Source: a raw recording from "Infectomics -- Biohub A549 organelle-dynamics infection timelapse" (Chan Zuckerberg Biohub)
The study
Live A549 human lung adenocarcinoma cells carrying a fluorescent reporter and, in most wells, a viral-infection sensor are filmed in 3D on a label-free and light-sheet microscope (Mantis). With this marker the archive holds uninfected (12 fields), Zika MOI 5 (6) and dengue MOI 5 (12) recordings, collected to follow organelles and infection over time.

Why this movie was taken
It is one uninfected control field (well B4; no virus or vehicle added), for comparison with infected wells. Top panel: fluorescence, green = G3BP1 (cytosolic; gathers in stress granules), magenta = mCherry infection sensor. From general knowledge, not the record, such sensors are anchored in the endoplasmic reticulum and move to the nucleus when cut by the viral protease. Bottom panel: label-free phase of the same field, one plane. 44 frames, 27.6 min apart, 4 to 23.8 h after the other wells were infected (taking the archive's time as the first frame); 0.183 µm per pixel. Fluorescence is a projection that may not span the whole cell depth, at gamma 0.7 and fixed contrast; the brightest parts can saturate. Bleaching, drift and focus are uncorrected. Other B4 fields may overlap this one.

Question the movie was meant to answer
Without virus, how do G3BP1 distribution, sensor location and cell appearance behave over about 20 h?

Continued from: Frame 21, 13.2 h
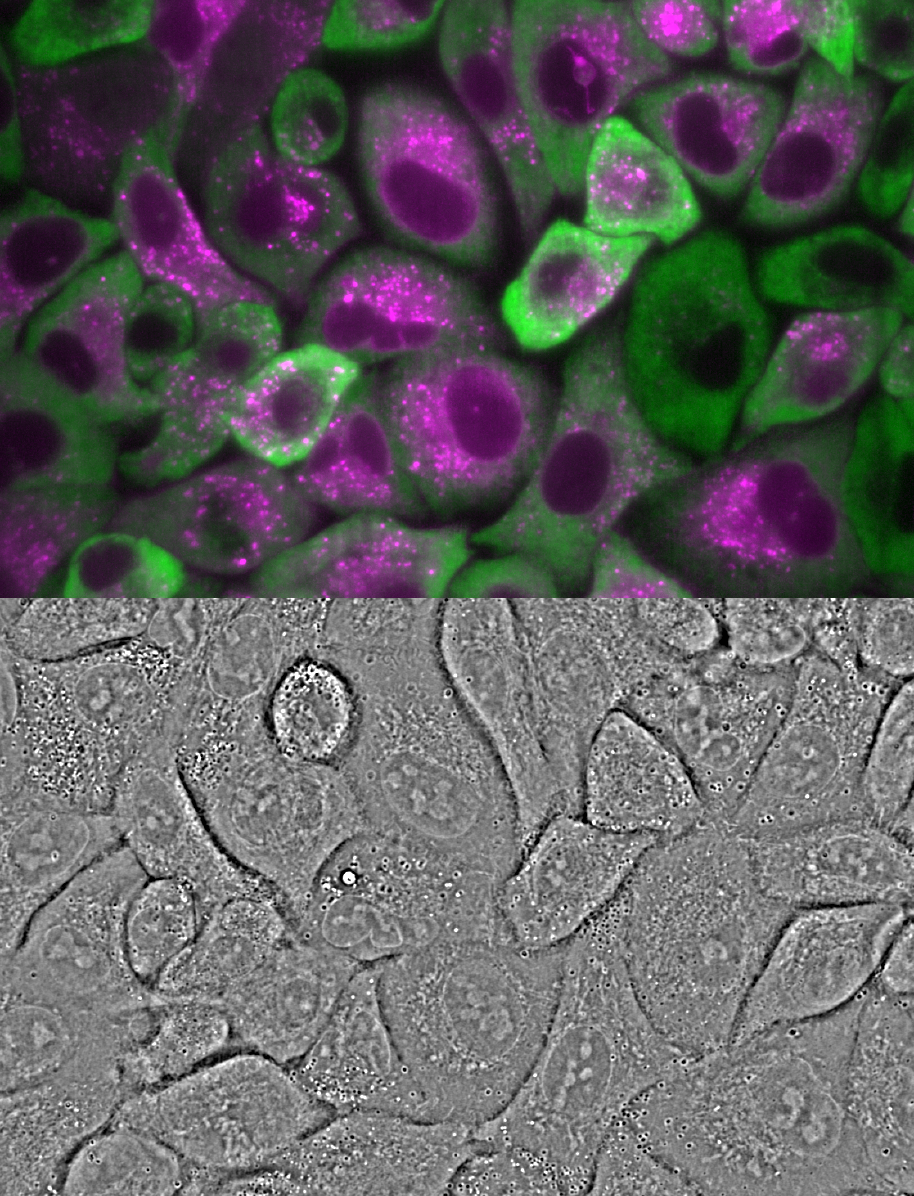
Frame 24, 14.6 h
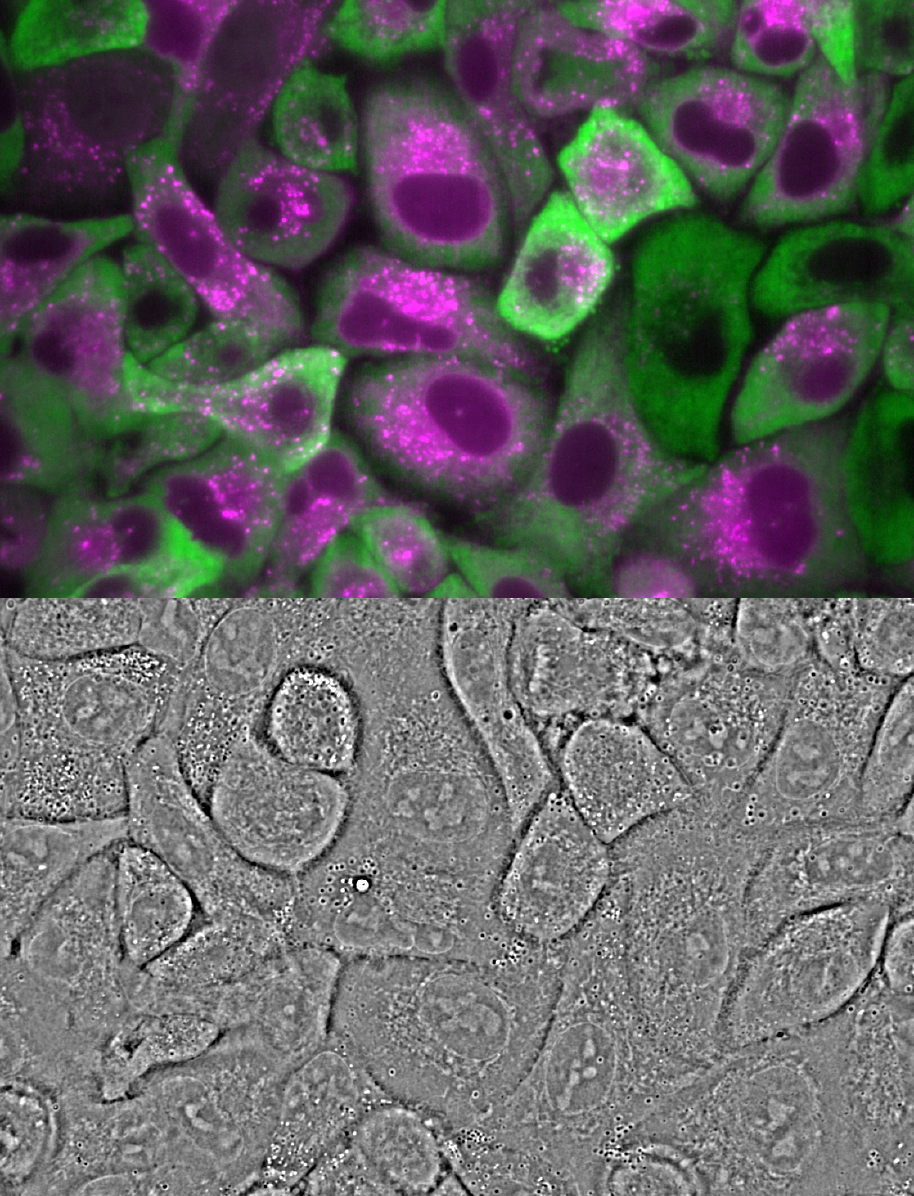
The lower-left cell has completed mitosis, confirming the suspected entry. By 13.7 h two small daughters lay side by side, and by 14.6 h both have spread, with irregular, enlarged nuclei that exclude G3BP1 again. The spread cell at the lower centre rounded by 13.7 h and then gave way to two small cells, so it probably divided too, partly hidden by the edge.

A cell near the upper edge is probably entering mitosis. Sensor-bright curved structures lay across its nucleus through 14.1 h, perhaps ER-linked envelope folds. By 14.6 h the cell has contracted, its nuclear outline is gone, and G3BP1 occupies a central area ringed by sensor puncta.

The upper teardrop daughter's nuclear lobes have drawn into one elongated body with narrow clefts, so it is consolidating slowly after all. The lower central bright G3BP1 cell shows a distinct nucleus, further weakening the mitosis idea, and briefly blebs at 14.1 h. Its left counterpart extends a long process carrying sensor puncta. G3BP1 forms no clear granules.

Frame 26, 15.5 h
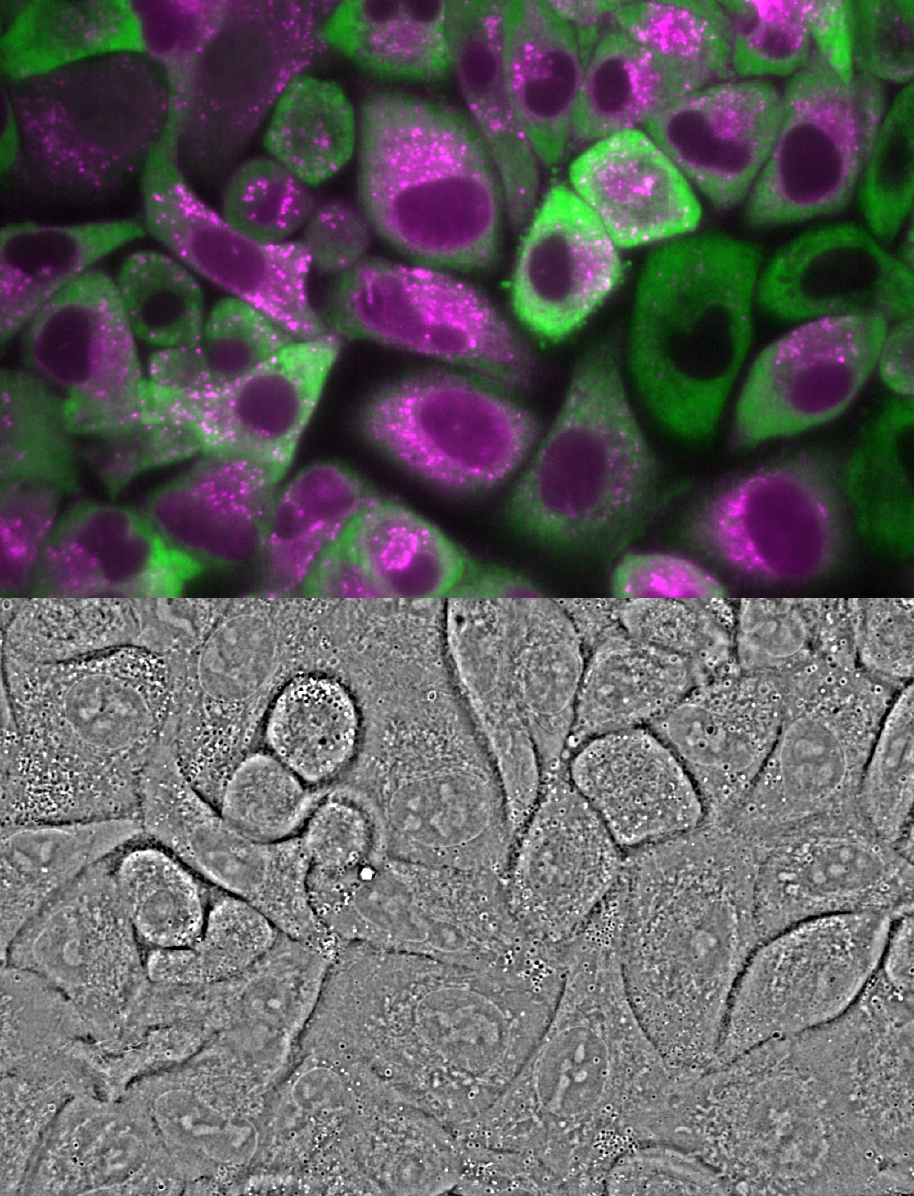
Two more cells complete mitosis, so division continues steadily in this uninfected sheet. The suspected cell near the upper edge did divide: by 15.1 h two neighbours with clear nuclei occupy its place, and by 15.5 h both have flattened. The sensor-rich cell left of centre lost its nuclear outline and rounded with scattered puncta by 15.1 h, then became two small round daughters by 15.5 h. The left daughter has larger, brighter puncta flanking a dark slit, probably condensed chromatin; the other holds fewer. This again suggests that organelles are shared unequally, though part of the second daughter may lie outside the imaged depth.

The dark gaps now surrounding the central cells probably do not mean that adhesion has failed. Phase still shows their spread margins, so the fluorescence plane has probably shifted upward, missing thin lamellae. For the same reason, the sensor-bright streaks over the upper teardrop daughter's nucleus may be membrane folds newly in view.

G3BP1 remains diffuse, and nuclear sensor persists without a convincing rise.

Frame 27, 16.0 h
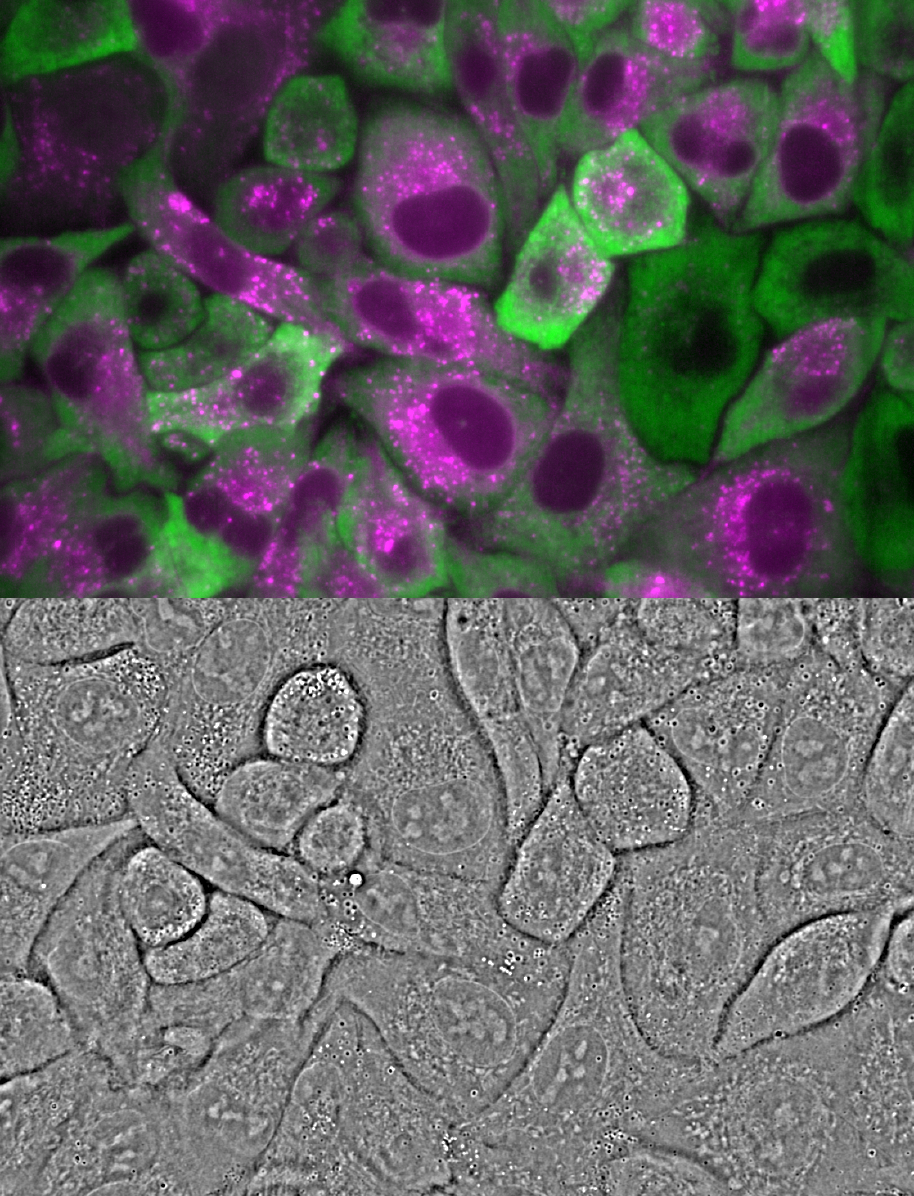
The sheet's apparent gaps close within one interval, too completely for wound-like resealing and in line with phase. This supports my reading that the fluorescence plane had moved up and now again includes thin basal lamellae. The membrane-like streaks over the upper teardrop daughter's nucleus vanish too, as expected if they lay near its top. Several nuclei look darker against brighter cytoplasm, so nuclear sensor readings depend partly on focus and this is not evidence of mCherry export.

Cell-shape change is real in phase. The left daughter of the latest division flattens and widens while its sister stays small and round, so respreading is unequal. The elongated sensor-rich cell beside them narrows into a tube, with puncta clumping at one end, and lower-centre cells push a pointed margin upward. The lower bright G3BP1 cell becomes angular and loses its small surface protrusions. A cell at the left edge has contracted; mitotic entry or simple retraction are both possible. G3BP1 still forms no clear granules.

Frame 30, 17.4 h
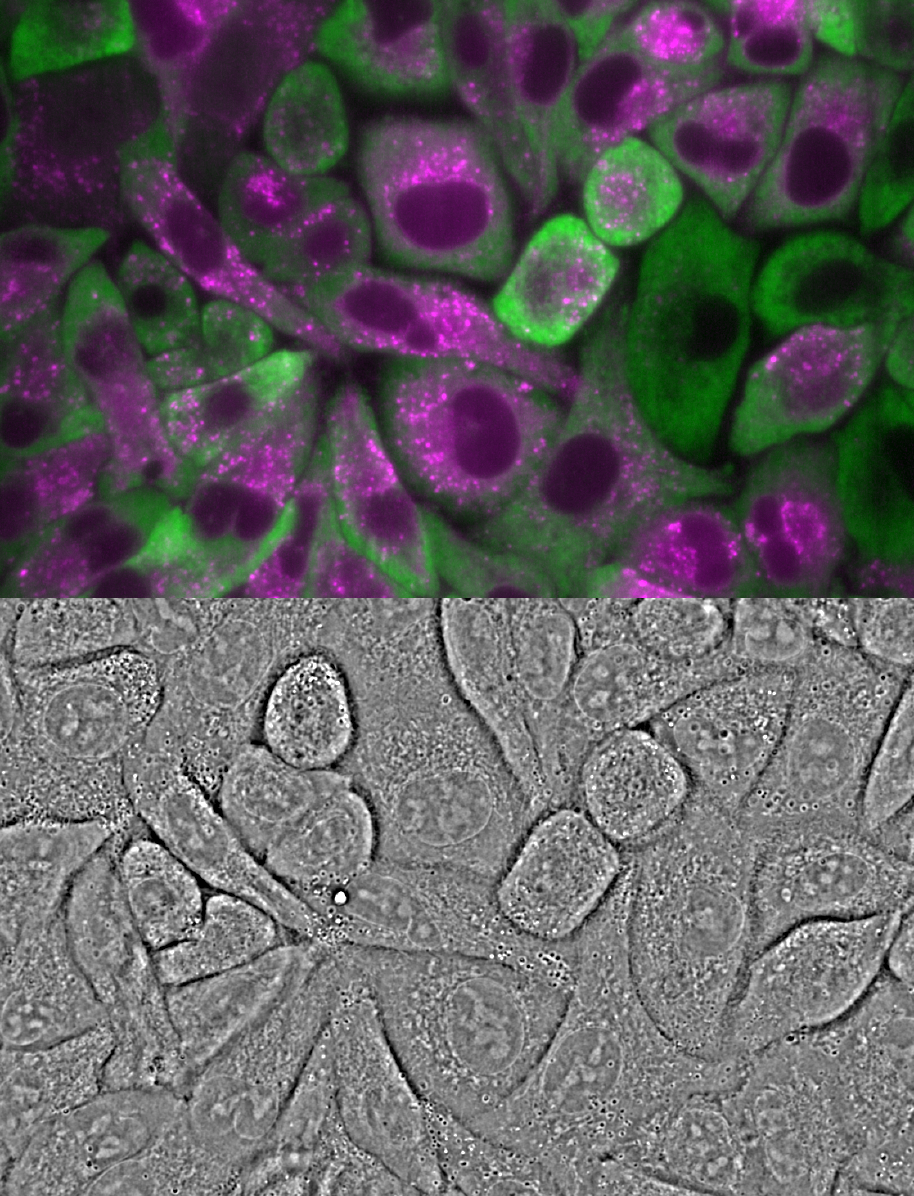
Another division runs to completion, now in the sensor-rich cell near the lower right. Its oval nucleus was intact at 16.0 h; by 16.4 h the cell had contracted and puncta surrounded a dark irregular patch, probably condensed chromosomes. Two small daughters were present by 16.9 h, and by 17.4 h both are spreading with lobed nuclei. Bright sensor clusters lie beside or over those nuclei, suggesting organelles regathering as the envelopes reform.

The daughters left of centre show that their unequal respreading was a delay: the smaller one has widened and enlarged its nucleus, nearly matching its sister.

Of the two very bright G3BP1 cells, the upper one changes more: it loses its corners, becomes nearly circular and shrinks from about 315 to 255 µm² between 16.4 and 17.4 h, with no clear nuclear shadow. Mitotic rounding is possible there but unproven. The lower one also becomes smoother, with a broad, faint nuclear shadow. At lower centre, cells extend tapered fronts toward one shared point, consistent with migration in a crowded sheet. The contracted left-edge cell has flattened by 16.4 h, when a small irregular nucleus appears among scattered puncta and then grows. That would fit mitosis with a sister outside the field, though a nucleus moving back into view after simple retraction is not excluded. G3BP1 forms no clear granules, and nuclear sensor shows no convincing rise.

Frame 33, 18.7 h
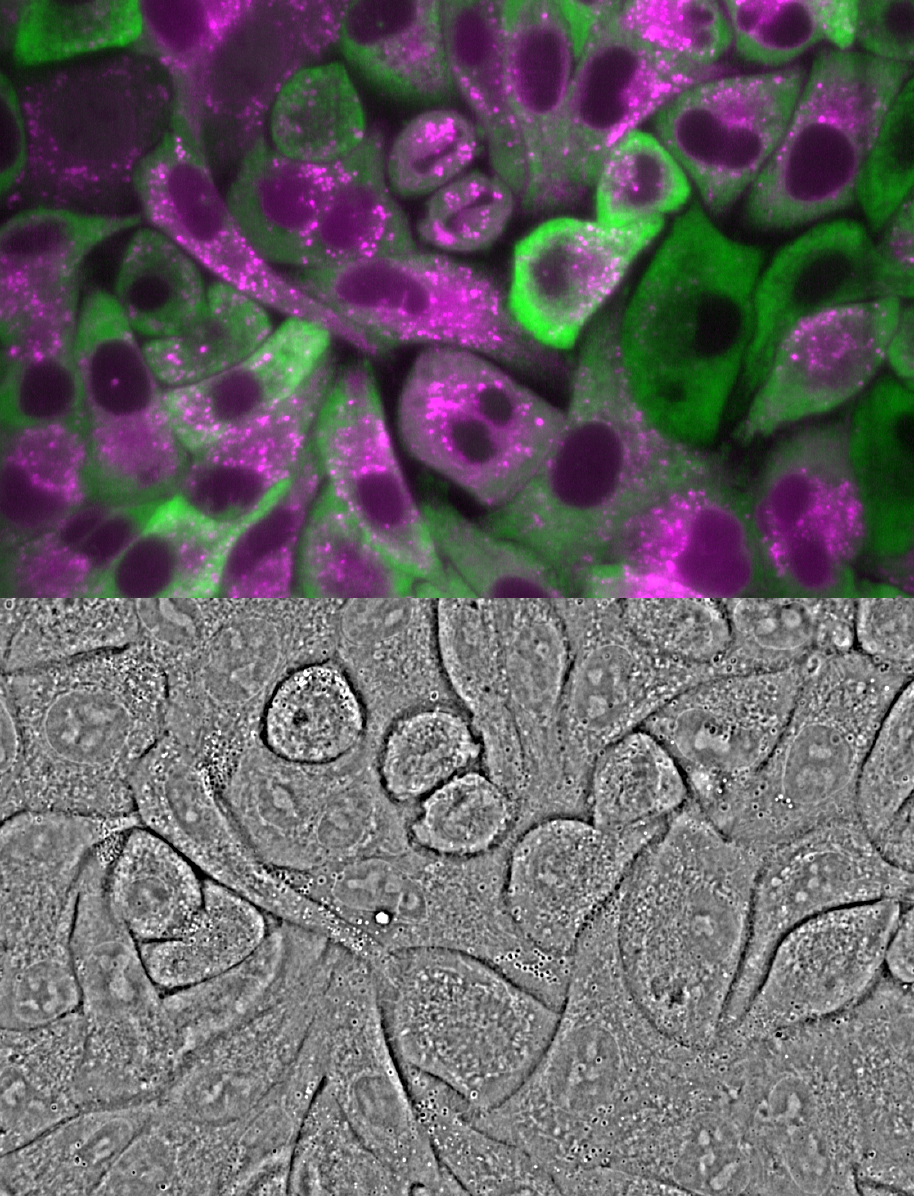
Two large central cells leave interphase, so division continues in this uninfected sheet. The upper one kept its nucleus through 17.8 h, rounded and lost its nuclear outline by 18.3 h, and by 18.7 h is two small daughters. Each has a dark slit, probably condensed chromatin, with sensor puncta on both sides. The lower one had an intact nucleus at 18.3 h; by 18.7 h it has contracted, and two compact patches exclude both reporters. These are probably chromosome masses after envelope breakdown; separation in anaphase or one irregular mass cut by the imaging plane would fit. The mCherry once held in its nucleus has probably mixed into the cytoplasm.

The upper very bright G3BP1 cell has probably divided too. At 17.8 h it is a small sphere without a nucleus, its G3BP1 reduced to the level of ordinary neighbours, with sensor puncta scattered around a dark ring that may be chromosomes. By 18.3 h a much smaller cell, clearly below its 17.4 h size, holds a sharp new nucleus with puncta on one side, and by 18.7 h it is spreading. Only one daughter is visible, so the sister may lie above or below the imaged depth; partial withdrawal of one cell from that depth is the alternative. Its lower partner respreads with a pointed margin and a clearer nucleus, after brief surface protrusions at 17.8 h that probably reflect cortical blebbing, so mitosis there is unlikely.

Earlier daughters on the left flatten with enlarging nuclei, and one lower-right daughter rebuilds a broad nucleus. G3BP1 forms no clear granules.

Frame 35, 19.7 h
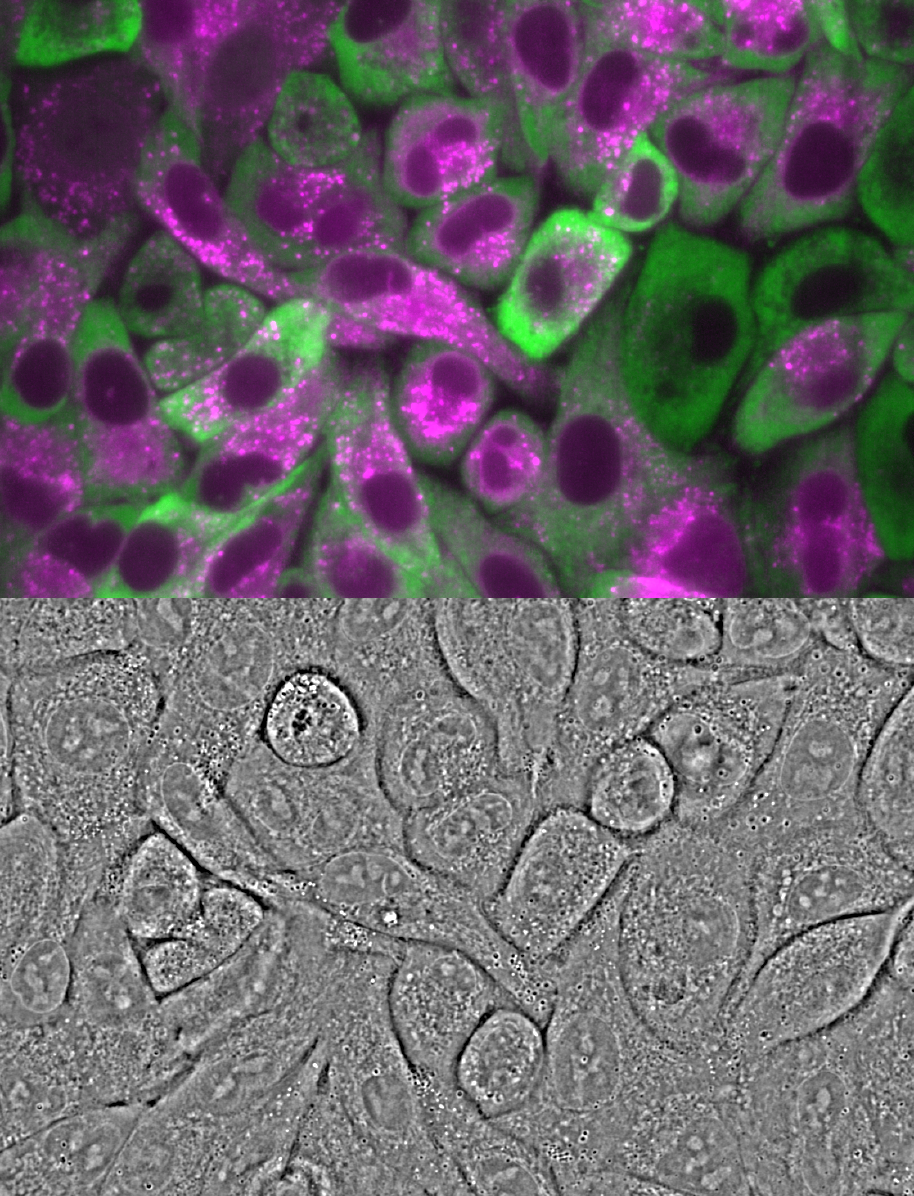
The lower central cell has divided, confirming that its two dark patches at 18.7 h were mitotic chromatin. By 19.2 h it was two rounded daughters of unequal size, each with an irregular dark chromatin band encircled by sensor puncta. By 19.7 h both are rebuilding nuclei, the larger daughter with puncta packed beside a round nucleus and the smaller one with a lobed nucleus.

The pair above is one step ahead. Its chromatin slits became curved nuclei by 19.2 h, and the cells have since flattened, with puncta gathered in the nuclear concavity, probably around the centrosome. The new nuclei in both pairs contain diffuse mCherry where chromatin had been dark. This again favours import of free mCherry as the envelope reseals, without viral protease.

The lower bright G3BP1 cell becomes angular while its small neighbour shows a clearer nucleus. A round cell at upper left stays rounded and gathers dark granules in phase; stress or early degeneration is possible but unproven. G3BP1 forms no clear granules.

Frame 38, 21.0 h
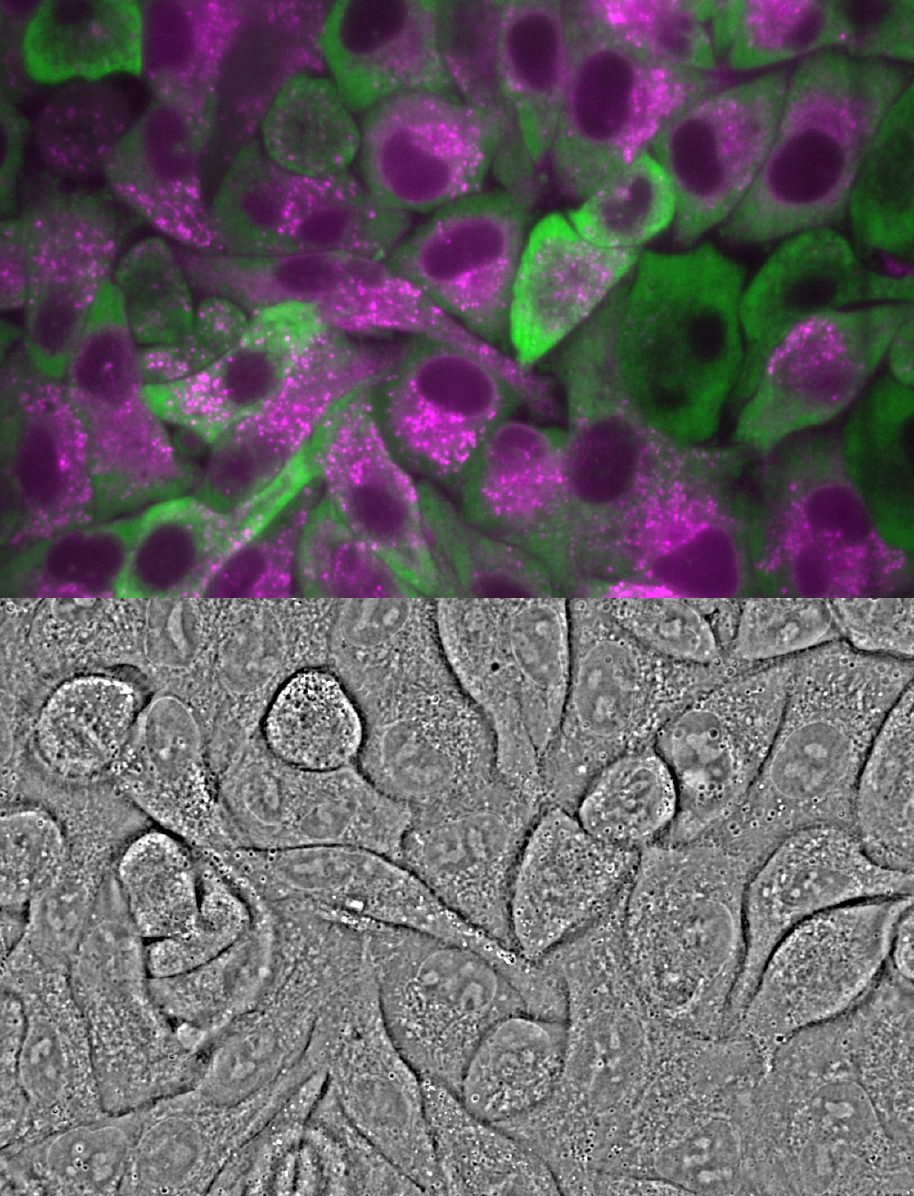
The lower central daughters progress into what is probably early G1. The larger daughter's nucleus grows into a broad oval by 20.6 h, while the smaller one stays rounded longer, then flattens as its nuclear lobes draw together. Their packed sensor puncta loosen into a juxtanuclear field, probably as microtubules redistribute endolysosomes. In the pair above, the curved nuclei fill out too, so post-mitotic lobing here resolves within about two hours. It was slower in the teardrop daughters. Diffuse mCherry persists in these nuclei without a clear rise.

The large, dim cell at upper left enters mitosis: still spread at 20.6 h, it is round by 21.0 h, with a straight bar across it in phase that is probably a metaphase plate.

The lower bright G3BP1 cell tapers and loses its clear nuclear shadow. Given earlier false alarms, and reduced nuclear contrast elsewhere, thickness or focus is likelier than mitosis. The round granular cell's dark cluster disperses, weakening my suggestion of degeneration. G3BP1 forms no clear granules.

